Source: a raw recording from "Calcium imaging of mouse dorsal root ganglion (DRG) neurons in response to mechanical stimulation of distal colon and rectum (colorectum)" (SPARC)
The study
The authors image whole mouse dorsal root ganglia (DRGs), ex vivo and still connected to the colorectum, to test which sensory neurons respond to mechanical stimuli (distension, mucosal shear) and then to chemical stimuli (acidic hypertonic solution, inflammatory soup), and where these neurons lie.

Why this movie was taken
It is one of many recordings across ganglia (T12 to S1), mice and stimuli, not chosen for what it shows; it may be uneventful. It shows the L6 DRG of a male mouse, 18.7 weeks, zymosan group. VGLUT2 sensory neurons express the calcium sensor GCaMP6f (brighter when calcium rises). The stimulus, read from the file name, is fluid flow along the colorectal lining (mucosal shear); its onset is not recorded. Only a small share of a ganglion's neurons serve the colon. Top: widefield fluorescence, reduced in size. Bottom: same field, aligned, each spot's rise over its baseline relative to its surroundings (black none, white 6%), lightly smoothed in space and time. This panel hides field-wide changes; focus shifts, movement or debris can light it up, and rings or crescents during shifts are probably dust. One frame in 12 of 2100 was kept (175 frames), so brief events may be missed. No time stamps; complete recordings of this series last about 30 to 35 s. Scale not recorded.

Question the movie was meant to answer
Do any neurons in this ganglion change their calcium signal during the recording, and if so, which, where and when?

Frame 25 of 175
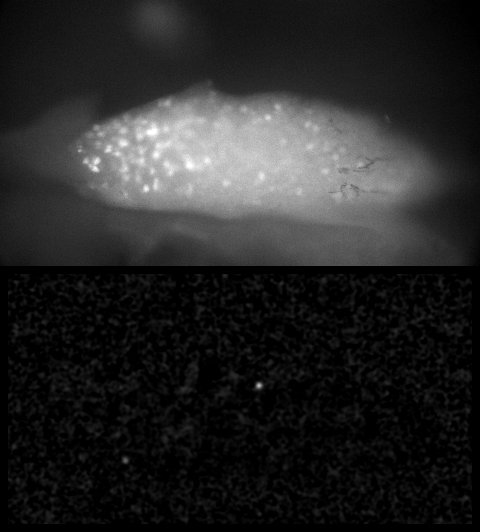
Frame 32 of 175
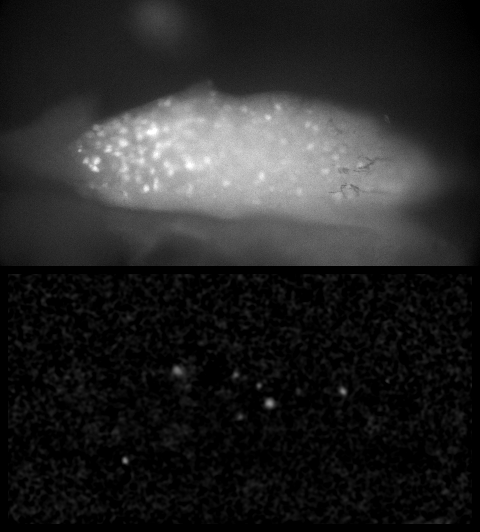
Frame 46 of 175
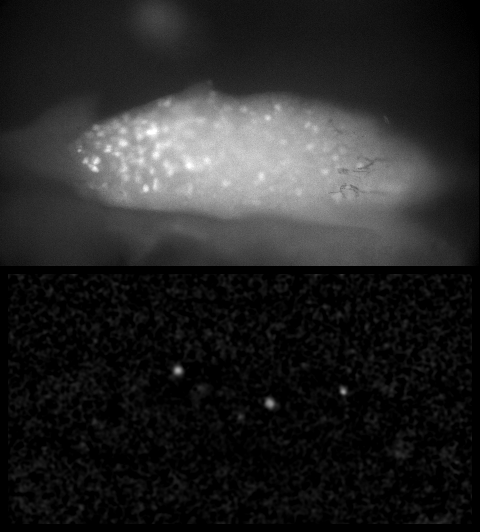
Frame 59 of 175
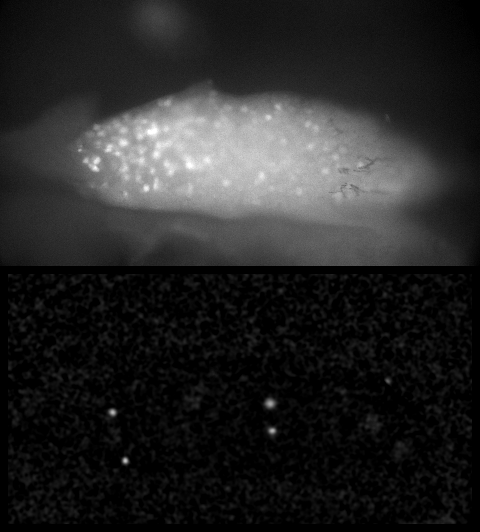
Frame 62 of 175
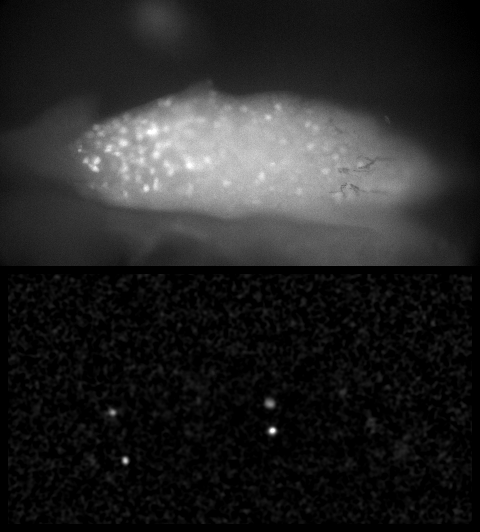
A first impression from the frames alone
The early recruitment may include more cells than the three counted in the notes. Frames: by frame 30 the central soma, the soma toward the crowded end and the one toward the pigmented end are rising, and the upper-middle partner and lower-edge soma are raised. A weak spot beside the central soma is also up at frame 30, and another faint one between the centre and the pigmented end is visible at 32 and 40. At frame 25 most of these are at background. Knowledge: a shared mechanical stimulus can start several afferents nearly together and then separate them by adaptation, and these cells do diverge into brief, few-second and very long responses. Inference: this is the best candidate for flow arrival or a colonic contraction, but chance clustering among spontaneously active cells remains possible and no stimulus time was recorded.

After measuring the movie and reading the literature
Gut flow may switch on three sensory neurons
Three nerve cell bodies in one mouse ganglion brighten within about a second of one another just after the tissue starts to jitter, which may mark the start of fluid flow through the gut, but the extra cells proposed for the group are mostly firing on their own or too faint to trust.

Colorectal afferents are a minority in the L6 ganglion, and some fire when fluid is driven along the gut lining (PMC6513768). The first reader saw several somata brighten around frames 30-46 and suspected flow arrival. The decisive tests, a valve log and full-rate onsets, cannot be run here, and the movie's own clustering test is borderline: 3 of 14 active sites start within seven frames of the presumed onset, p=0.016 to 0.071 depending on threshold.

What is seen is solid for three cells. The central soma and those toward the crowded and pigmented ends rise 4-6% from frames 29-30. The rise survives without alignment or local normalisation, and replaying the measured tissue displacement on a still image gives 0.3% or less. Keeping one frame in 12 cannot create events lasting 20 frames or more, though it limits onset timing to about a frame and can miss brief events. The lightly time-smoothed lower panel was not used for these traces.

The ganglion is still until frame 26, jitters from 27 to 140, then settles. Two other shear recordings have similar windows and a fourth has none. The source runs valves and camera from one program. I infer, without proof, that jitter marks flow. The cells start two to three frames after it. Only the central one stays raised for most of the window.

The second shear run of this ganglion supports the link: 3 of 10 sites switch on at jitter onset, p=0.002, including two of the same cells. Against it, the central soma does not repeat. Distension movies give 3 of 14 (p=0.07-0.14) and 2 of 23 (p about 0.5), so neither a general response nor specificity to shear is established.

The enlarged cluster is not supported. The lower-edge soma is already rising by frame 23 and is highest after the jitter stops. The partner's event at frame 26 is one of several in this movie, although it responds by +16% at onset in the second run. The weak neighbour climbs slowly from before the jitter and does not repeat; the faint spot is within what a half-pixel shift produces.

Stimulus onset is therefore the likeliest reading (about 70%) for three cells and no more. Different durations fit different adaptation but that is untested. Shear responses in scattered L6 somata are already published by this laboratory, so the biology is ordinary; what may be useful is the jitter as a substitute stimulus clock.

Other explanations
Chance clustering of spontaneously active cells, about 15%. For: borderline p in the main movie, blind scan reaches 5 in 12% of shuffles, several cells active before jitter. Against: second run 3 of 10, p=0.002, with two of the same cells.

Distension, filling pressure or a contraction, rather than mucosal shear, about 15% as the sole cause and possible as a contributor. For: 343,126 and 178,104 start near first jitter in Lyr2_2d too (3 of 14, p=0.07-0.14). Against: the near-equal 110-frame jitter windows look programmed.

Motion, focus or processing artefact, under 2% for the three somata. Against: displacement simulation gives 0.3% or less; blur gives under 0.2%; unregistered raw traces keep the rise. It is the preferred reading for the faint spot and for crack edges such as 361,166 (up to 4.2% from a shift).

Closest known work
Nearest: PMC6513768 (opened), same laboratory and mouse cross. 791 colorectal afferents, 90.7% in L6; mucosal and muscular-mucosal classes respond to luminal shear and are widespread in L6; Fig 3C caption shows a typical shear response. Same: shear recruits scattered L6 somata. Differs: pooled classes; in the parts read, no group onset timing.

PMC7991386 (opened): same system and evoked shear responses; motion treated as an artefact to correct.

PMC3791392 (not opened, abstract opening only): stretch-activated firing at spinal afferent endings in mouse colon; different site and stimulus.

Left as new: no new biology. Only the practical idea that residual jitter may supply a missing stimulus time for these files, which needs a valve log to prove.

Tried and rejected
A blind scan for the densest onset window does not single out this cluster beyond chance (12%). My earlier count of 4 of 10 (p=0.0005) in the second run is reduced to 3 of 10 because one hit was not a sustained rise. An automatic motion threshold failed where baseline spread was near zero (other2), so a fixed 0.15-px threshold was used. Simultaneous capture of Lyr1 and Lyr2 was tested and rejected: jitter windows and cell traces differ. Cell detection in the T12 movie with jitter found no active site, so it neither supports nor refutes. Pigmented-zone sites were set aside; 374,158 is +4.2% in shear run 1 but +1.7% in the main movie, within its +1.9% shift sensitivity. Sites left of x=105 and right of x=350 were excluded from the onset counts.

